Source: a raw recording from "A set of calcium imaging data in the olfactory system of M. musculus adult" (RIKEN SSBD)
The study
The authors use in vivo two-photon GCaMP imaging at several stages of the adult mouse olfactory system (sensory neurons, their axon terminals, mitral/tufted cells) to compare activity during nasal airflow and during odors at several dilutions.

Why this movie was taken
It is one trial of a concentration series with valeraldehyde and benzaldehyde in a tracheotomized mouse; here valeraldehyde 1:100 (read from the file label). GCaMP3 (brighter when calcium rises) is in mitral/tufted cells, probably their dendrites in glomeruli (inferred). Artificial sniffing runs at one cycle per 0.6 s (inferred). Both panels show the same 509 x 24 µm strip, 0.66 µm per pixel, enlarged 3x. Top: fluorescence, lightly smoothed. Bottom: dF/F against the mean of 48-53 s, 4 µm blur: black no change, red +30%, yellow +80%, white +150% or more, blue -25%, cyan -50%. There are 207 frames, 0.106 s apart, each the mean of 3 scans, covering 48.0-69.8 s of a 73 s recording. Stimulus times are not recorded; odor onset near 55 s is inferred from sampled trials of the series, and offset is unknown. No motion or bleaching correction; detector offset not subtracted.

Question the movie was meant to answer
Does mitral/tufted calcium change along the strip around odor presentation, and if so where, when, in which direction, and with any relation to the sniff cycle?

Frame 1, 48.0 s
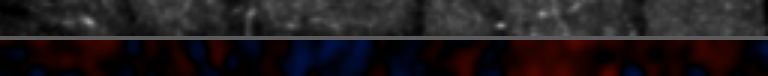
Mitral and tufted cells, the output neurons of the olfactory bulb, each send an apical dendrite into one glomerulus, where it branches into a tuft. There it receives glutamate from the axons of sensory neurons that share one odorant receptor, while periglomerular and short-axon cells supply local inhibition. Excitation opens calcium channels and NMDA receptors, so GCaMP3 brightens. Inhibition can only show as dimming if the cells already hold some calcium from ongoing firing. The tracheotomy separates nasal airflow from breathing, and because sensory neurons in other work respond to airflow pressure as well as odor, the artificial sniff alone may drive these cells. Valeraldehyde at 1:100, a fairly strong dose, will test which glomeruli are excited, suppressed or left alone.

At 48.0 s, before the inferred odor onset, the tissue is at rest. Diffuse neuropil with a few brighter spots and short processes, probably dendrites or small somata, is divided by dark gaps that are probably vessels or glomerular borders. Calcium departs only weakly from the baseline mean, slightly up in the compartment between the two most distinct gaps and slightly down in part of its neighbour. These patches could be sniff-phase or spontaneous activity, but noise or slight tissue motion could produce them too, and one frame cannot separate these.

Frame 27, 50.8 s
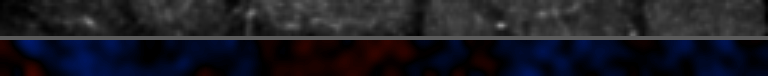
Before odor, the mitral and tufted tufts fluctuate around baseline once per sniff, in a pattern that follows compartments. The neighbour of the gap-bounded compartment peaks near 48.4, 49.0, 49.6, 50.2 and 50.8 s and dips slightly below baseline between these times, a swing of only about 7% from low to high. The half of the gap-bounded compartment farther from it swings by a similar amount, but peaks about half a cycle later, near 48.6, 49.3, 49.8 and 50.4 s. The far end of the strip rises by about 7% once, at 49.0-49.3 s.

The spacing of these peaks is 0.60 s, the inferred sniff cycle, which favours sniff-locked calcium over random noise. In other work, airflow drives mitral and tufted cells at different sniff phases, with inhibition delaying some mitral cells; that may explain the opposition here. The tissue moves by less than about 0.1 µm sideways over the cycle, but small spots change sharpness with it, so a slight axial movement remains possible.

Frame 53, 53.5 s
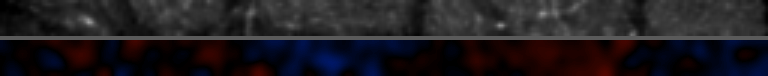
Before odor, mitral and tufted tufts keep oscillating around a stable mean, and the case for sniff locking strengthens. The neighbour of the gap-bounded compartment is high near 51.3, 52.0, 52.6 and 53.1 s and low near 51.7, 52.2, 52.9 and 53.5 s, one swing per 0.60 s with no growth or decline. The far half of the gap-bounded compartment swings the opposite way with similar size.

The half facing the neighbour oscillates much more weakly, and at 52.1 s it dips while the rest is slightly up, so the compartment may contain more than one glomerulus. Different airflow drive or inhibitory delay probably sets these phases. The dips are relative to the cycle mean, so they need not be inhibition; calcium may simply be decaying between sniffs. Sniff-linked motion could contribute, though structures stay in place. No sustained change suggests odor yet.

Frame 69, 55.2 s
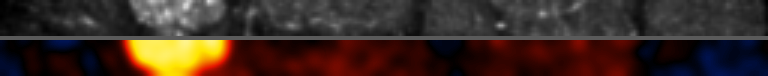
Odor drive has probably arrived, and it strongly excites one glomerulus. The oscillation runs as before until 55.0 s. The compartment beyond the neighbour, away from the gap-bounded one, then rises by about 35% at 55.1 s and about 80% at 55.2 s, within half a sniff. Its rounded outline, visible width of roughly 60 µm and bright dendrite-like texture fit the tuft of one glomerulus. Sensory axons carrying a sensitive receptor probably fire together there, and their glutamate depolarizes the mitral and tufted dendrites; at 1:8100 in another trial of this mouse, the same territory is again the first and one of only two to respond strongly. The abrupt edge shows that tissue just outside is not similarly excited, and so large a gain with structures in place rules out motion.

The neighbour and the far half of the gap-bounded compartment are weakly up, by about 8%, while the half facing the neighbour is still at baseline. The neighbour was low one and two cycles earlier, so odor may be overriding its airflow rhythm, through weak input or shifted timing; scattered light could add a little nearby. The far end is slightly low, within earlier fluctuation, so suppression is not shown.

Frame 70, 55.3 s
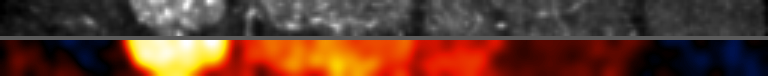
Odor drive spreads to more glomeruli within about 0.1 s, well under one sniff. Mitral and tufted tufts in the first glomerulus climb to about +105% on average and +135% in their brightest part, and the neighbour jumps from weakly up to roughly +35-60%. This is far above its airflow swing, at a phase near its earlier lows, so odor now dominates there. Scattered light cannot explain it, since the rise is strongest well inside the neighbour.

The gap-bounded compartment splits: the half facing the neighbour reaches about +25-35%, while the other half stays only weakly up. This supports the earlier suggestion that it holds more than one glomerulus, each with its own receptor input.

The neighbour's delay probably reflects less sensitive receptors, since at 1:8100 this territory barely responds. The near half does respond strongly at 1:8100 and lags the first glomerulus there too, so its delay more likely reflects slower axons or local inhibition than low sensitivity; GCaMP3's slow rise blurs exact latencies. The far end stays near baseline or slightly low, within earlier fluctuation, so excitation is selective and suppression remains unshown.

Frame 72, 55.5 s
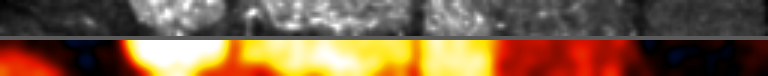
Odor-driven glutamate input now recruits the mitral and tufted tufts of several glomeruli within one sniff. The neighbour climbs to roughly +80-150%, and the near half of the gap-bounded compartment catches up, from about +30% to about +100%. Both rise fastest by 55.4 s and then more slowly. Fine dendrite-like processes brighten in place, so this is calcium entry rather than movement.

The gap-bounded compartment's other half reaches only about +20-30%, with a sharp border between the halves. Two glomeruli with different receptor input now look likely. The near half's lag did not mean a weak final response, so its sensory axons or mitral cells may simply fire later in the sniff.

Beyond the first glomerulus, a new patch at the strip's edge rises to about +30-40% and persists, probably part of another glomerulus. Tissue between them stays near baseline or slightly low, and so does the opposite end, so strong odor input still spares some territories. The first glomerulus now exceeds the +150% display limit across most of its width, hiding any further rise there.

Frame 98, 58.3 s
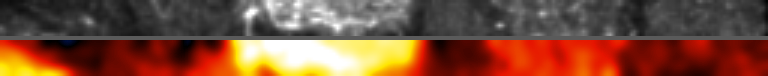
Mitral and tufted tufts now separate into transient and sustained responders. The first glomerulus is above +150% in its core at 55.9 s, falls to about +80-100% by 56.5-56.7 s and is only weakly up by 57.8 s. The near half of the gap-bounded compartment peaks at 55.7-56.4 s, then collapses to about +10% by 58.3 s. It halves every 0.33 s, so fast that its drive probably stopped abruptly.

The neighbour stays at or above +150% in its core until about 57.5 s and the edge patch declines only slowly, so odor offset explains the collapses poorly. Both collapsing glomeruli are sensitive: at 1:8100 in this mouse they respond strongly and keep pulsing. Strong odor may therefore push their sensory neurons into adaptation or spike failure, or inhibition may silence axon terminals or output cells, as proposed for high-affinity mitral/tufted glomeruli that respond less at higher concentration (PMC11908152).

At 55.8-56.1 s, one sniff after the first wave, a second wave lifts the compartment's other half to about +45% and the tissue between the edge patch and first glomerulus to about +40%. The other half then pulses with the sniff, reaching about +50% by 57.4 s, confirming separate kinetics across that border. The opposite end turns positive from about 56.6 s and already pulses. No clear suppression appears.

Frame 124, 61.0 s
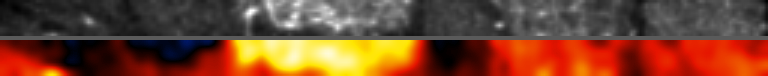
Odor drive is weakening, but continues in the neighbour more than five seconds after the first response, and each sniff now stands out in it. Its mitral and tufted tufts slip from about +145% in their core at 58.4 s to about +95-120% by 61.0 s, far more slowly than the near half's earlier collapse, so GCaMP3 decay alone cannot explain the plateau. From about 59 s they rise and fall by some 15-25% every 0.6 s. Continued glutamate input, probably reduced by adaptation or presynaptic inhibition, fits better; calcium dips that deepen between sniffs would appear as the indicator leaves its ceiling. The edge patch falls to about +20-30%, while one focal spot, probably a dendrite, stays near +80%.

The near half stays close to baseline. A small part of the first glomerulus sits 5-10% below it from 58.7 s, while other parts remain weakly up. Persistence across sniff phases hints at suppression after strong excitation, but the dip is small and bleaching or drift could contribute.

The opposite end peaks once per sniff, near 58.6, 59.2, 59.8, 60.4 and 61.1 s, each peak slightly higher than the last, from about +24% to +32%. The gap-bounded compartment's other half pulses close to the same times. This is sniff-locked input on a slow rise, which pure baseline drift cannot explain.

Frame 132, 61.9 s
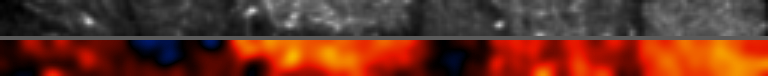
Odor delivery has probably just ended, because several territories change together at about 61.2 s. The neighbour's trough falls from about +95% to about +60% in its core at 61.3 s and +47% at 61.9 s, while its mitral and tufted tufts still recover to about +100% at 61.5 s. The edge patch sinks from about +20% to near +5% except for small spots. In the other trials of this mouse examined, with either odor and several dilutions, responding territories also step down or begin to fall at 61.2-61.6 s, so an end of odor some six seconds after onset fits better than a change in this glomerulus alone. Each sniff still renews sensory input to the neighbour, perhaps from residual odor. The fall between sniffs is no faster than the near half's earlier collapse, so calcium decay can account for it without a focus shift.

The opposite end instead jumps from about +20% at its 60.8 s trough to about +50% at 61.6-62.0 s, beyond its usual pulse. This looks like an off response or release from inhibition as odor ends; mitral and tufted cells that prefer falling concentration are known (PMC6397952). Slow tissue drift is present here but would not brighten the whole territory evenly.

The gap-bounded compartment's other half keeps pulsing at about +20-35%, and a part of the first glomerulus stays 5-10% low.

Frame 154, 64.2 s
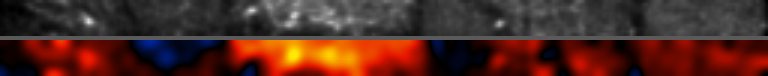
After the probable end of odor, the neighbour's mitral and tufted tufts still receive sniff-timed drive, while the excitation elsewhere is withdrawn. Their core reaches about +100% at 62.2 s and about +92-95% at 62.7, 63.3 and 64.0 s, and falls to about +50% between, one pulse per 0.6 s with little run-down. These peaks match the phase of its pre-odor rhythm but are about five times larger, so the lingering odor input probably enlarges an airflow-timed drive. Residual odor in the nose or slow unbinding from its receptor could keep it active. Spots near the edge patch swing oppositely, with about the same size and phase as before odor, so that rhythm is not an odor response, and focus shift could contribute to it.

The opposite end drops from its peak near +50% to troughs of about +15%, still pulsing with the sniff, and the gap-bounded compartment's other half from about +30% to near +10%. This decline over about two seconds is slower than GCaMP3 decay alone, so their drive probably fades gradually as odor clears or inhibition returns.

Part of the first glomerulus stays about 5-10% low at every phase. After weak odor at 1:8100 it is also about 8% low once the odor response ends, which favours suppression or lost resting activity, though bleaching remains possible.

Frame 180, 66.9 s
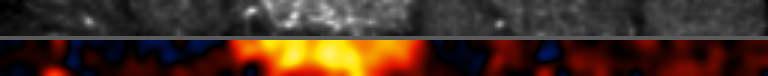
Sniff-timed pulses continue in the neighbour's mitral and tufted tufts some five seconds after the probable end of odor, while the slow responders settle. Its core peaks once per sniff at about +90% at 64.5 s, +85% at 65.1 s and close to +80% at 65.7-66.9 s, with troughs sinking from about +50% to +40%, so the drive runs down slowly. Its sensory axons therefore probably still receive effective odor from what remains in the nose or on the receptors; the pre-odor airflow swing was far smaller.

The opposite end also pulses with each sniff, but its peaks fall from about +23% at 64.6 s to below +10% by 66.3 s, and the gap-bounded compartment's other half reaches baseline. Input to them fades while the neighbour's persists. Higher receptor thresholds or returning inhibition could separate these territories as residual odor falls.

Spots near the edge patch still oppose the neighbour with their pre-odor size. Slow drift of 1-2 µm in the tissue, strongest near the opposite end, makes small spots and dark edges less reliable here. Part of the first glomerulus remains 5-10% low, though patchier at 66.9 s.

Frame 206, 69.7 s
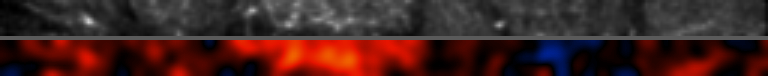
The first glomerulus regains excitatory drive about ten seconds after its response collapsed. Its mitral and tufted tufts return sniff by sniff: part of the territory is still 5-10% low between sniffs at 67.3-67.8 s, but its mean pulses reach +4% at 67.5 s, +9% at 68.1 s, about +20% at 68.7 s and +24% at 69.3 s, falling to about +9% by 69.7 s. The same rounded territory and its fine processes brighten again. These peaks fall with the neighbour's, as odor-timed input would, and growing from one sniff to the next they show that sniff timing alone did not restore them.

Its sensitive sensory neurons may have stopped firing under strong odor and restarted as residual odor fell into the range they can follow, since at 1:8100 this glomerulus pulses with every sniff; release from inhibition could look alike. The earlier dip now looks more like reversible silencing than bleaching.

The neighbour still pulses, with a core between about +70-75% and +30-35%. The near half, equally responsive at 1:8100, gains at most +4-5%. A thin process, probably a dendrite, appears at the opposite end, and a small patch in the gap-bounded compartment's other half stays about 5-15% low; the tissue has drifted by a micrometre or more in both places, so focus may explain them.

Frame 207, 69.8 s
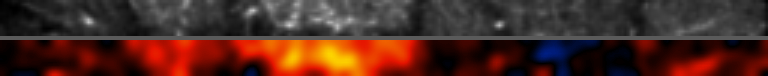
A new pulse of excitation begins in the first glomerulus and the neighbour together, within about 0.1 s. The mitral and tufted tufts in the first glomerulus rise from about +9% to +22% on average, and those in the neighbour's core from about +33% to +53%. This fits the next sniff after the peaks at 68.7 and 69.3 s, so the first glomerulus's recovered drive is repeatedly sniff-timed. Each inhalation probably makes the sensory axons of both glomeruli release glutamate at a similar phase.

Spots near the edge patch fall slightly as they rise, as they did before odor, so this opposition is not part of the odor response. The thin process at the opposite end stays near +20-30%, and the low patch in the gap-bounded compartment's other half stays about 5-15% down, so neither follows this upswing.

The recording thus ends with the near half still close to baseline, while the first glomerulus has recovered: similar early collapses led to different later states. The drive comes so long after the probable end of odor that residual odor is the likeliest source, but without an odor monitor continued delivery is not excluded.

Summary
Each mitral or tufted cell samples one glomerulus, where sensory axons sharing a receptor excite its dendritic tuft and local interneurons shape the result. GCaMP3 reports the resulting calcium. From 48.0 to 55.0 s, fluctuations of a few percent repeated by compartment every 0.60 s, the inferred sniff, as airflow drive would. From 55.1 to 55.5 s, probably as valeraldehyde arrived, the first glomerulus rose, then its neighbour and the near half of the gap-bounded compartment; a second wave at 55.8-56.1 s lifted the compartment's other half. The first exceeded +150% in its core, then became weak by 57.8 s and 5-10% low in part. The near half collapsed to about +10% by 58.3 s and stayed near baseline. At about 61.2 s odor probably ended: the neighbour stepped down, the edge patch collapsed and the opposite end jumped to about +50%. The neighbour then pulsed with each sniff to the end, its core peaks falling from about +100% to +70%, while the other half and opposite end faded by about 66 s. From 67.5 s the first glomerulus recovered in growing pulses, to about +24% at 69.3 s. Adaptation, spike failure and inhibition could each explain parts of this sequence.

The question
The movie answers largely. Where, when and in which direction excitation occurred are clear: the 55.1-55.5 s frames show selective, staggered rises, 58.3 s separates transient from sustained responders, and later frames show persistent activity in the neighbour. That odor caused them is likely: onset and offset are not recorded, but other trials of this mouse respond from about 55 s and step down or begin to fall near 61.2-61.6 s. Suppression is only suggested: part of the first glomerulus was 5-10% low between 58.7 and about 67.8 s, a similar dip followed its response at 1:8100, and its recovery argues against bleaching. Sniff relation is strong in timing: a 0.60 s period before and after odor, at nearly the same phase in the neighbour. No airflow trace confirms it, and sniff-linked focus shift may contribute to the weak pre-odor rhythm. One trial at this dilution cannot show repeatability.

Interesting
1. The first glomerulus fell silent while its neighbour stayed active, then recovered sniff by sniff from 67.5 s. At 1:8100 it pulsed throughout the odor, so the silencing depends on strong odor. Sensitive sensory neurons may stop firing and restart as odor falls; inhibition, proposed for sensitive mitral/tufted glomeruli (PMC11908152), could look alike. Elsewhere, mitral/tufted suppression nearly always came with reduced glutamate input (PMC8059884). The time course is clear, the cause uncertain. Image sensory axon terminals across dilutions with an odor-concentration monitor, and block GABA receptors locally.

2. The two halves of the gap-bounded compartment differed: the near half peaked and collapsed, while the other reached about +45% one sniff later and kept pulsing. They are probably two glomeruli with different receptor input; I am fairly confident. Three-dimensional imaging with glomerular labelling and other odorants would test this.

3. The opposite end rose from about +20-30% to +50% just as the neighbour and edge patch stepped down near 61.2 s. This may be an off response or release from inhibition. Confidence is moderate, because offset is inferred and the tissue drifts slightly there. Record valve times, vary odor duration, and co-image a calcium-insensitive marker.

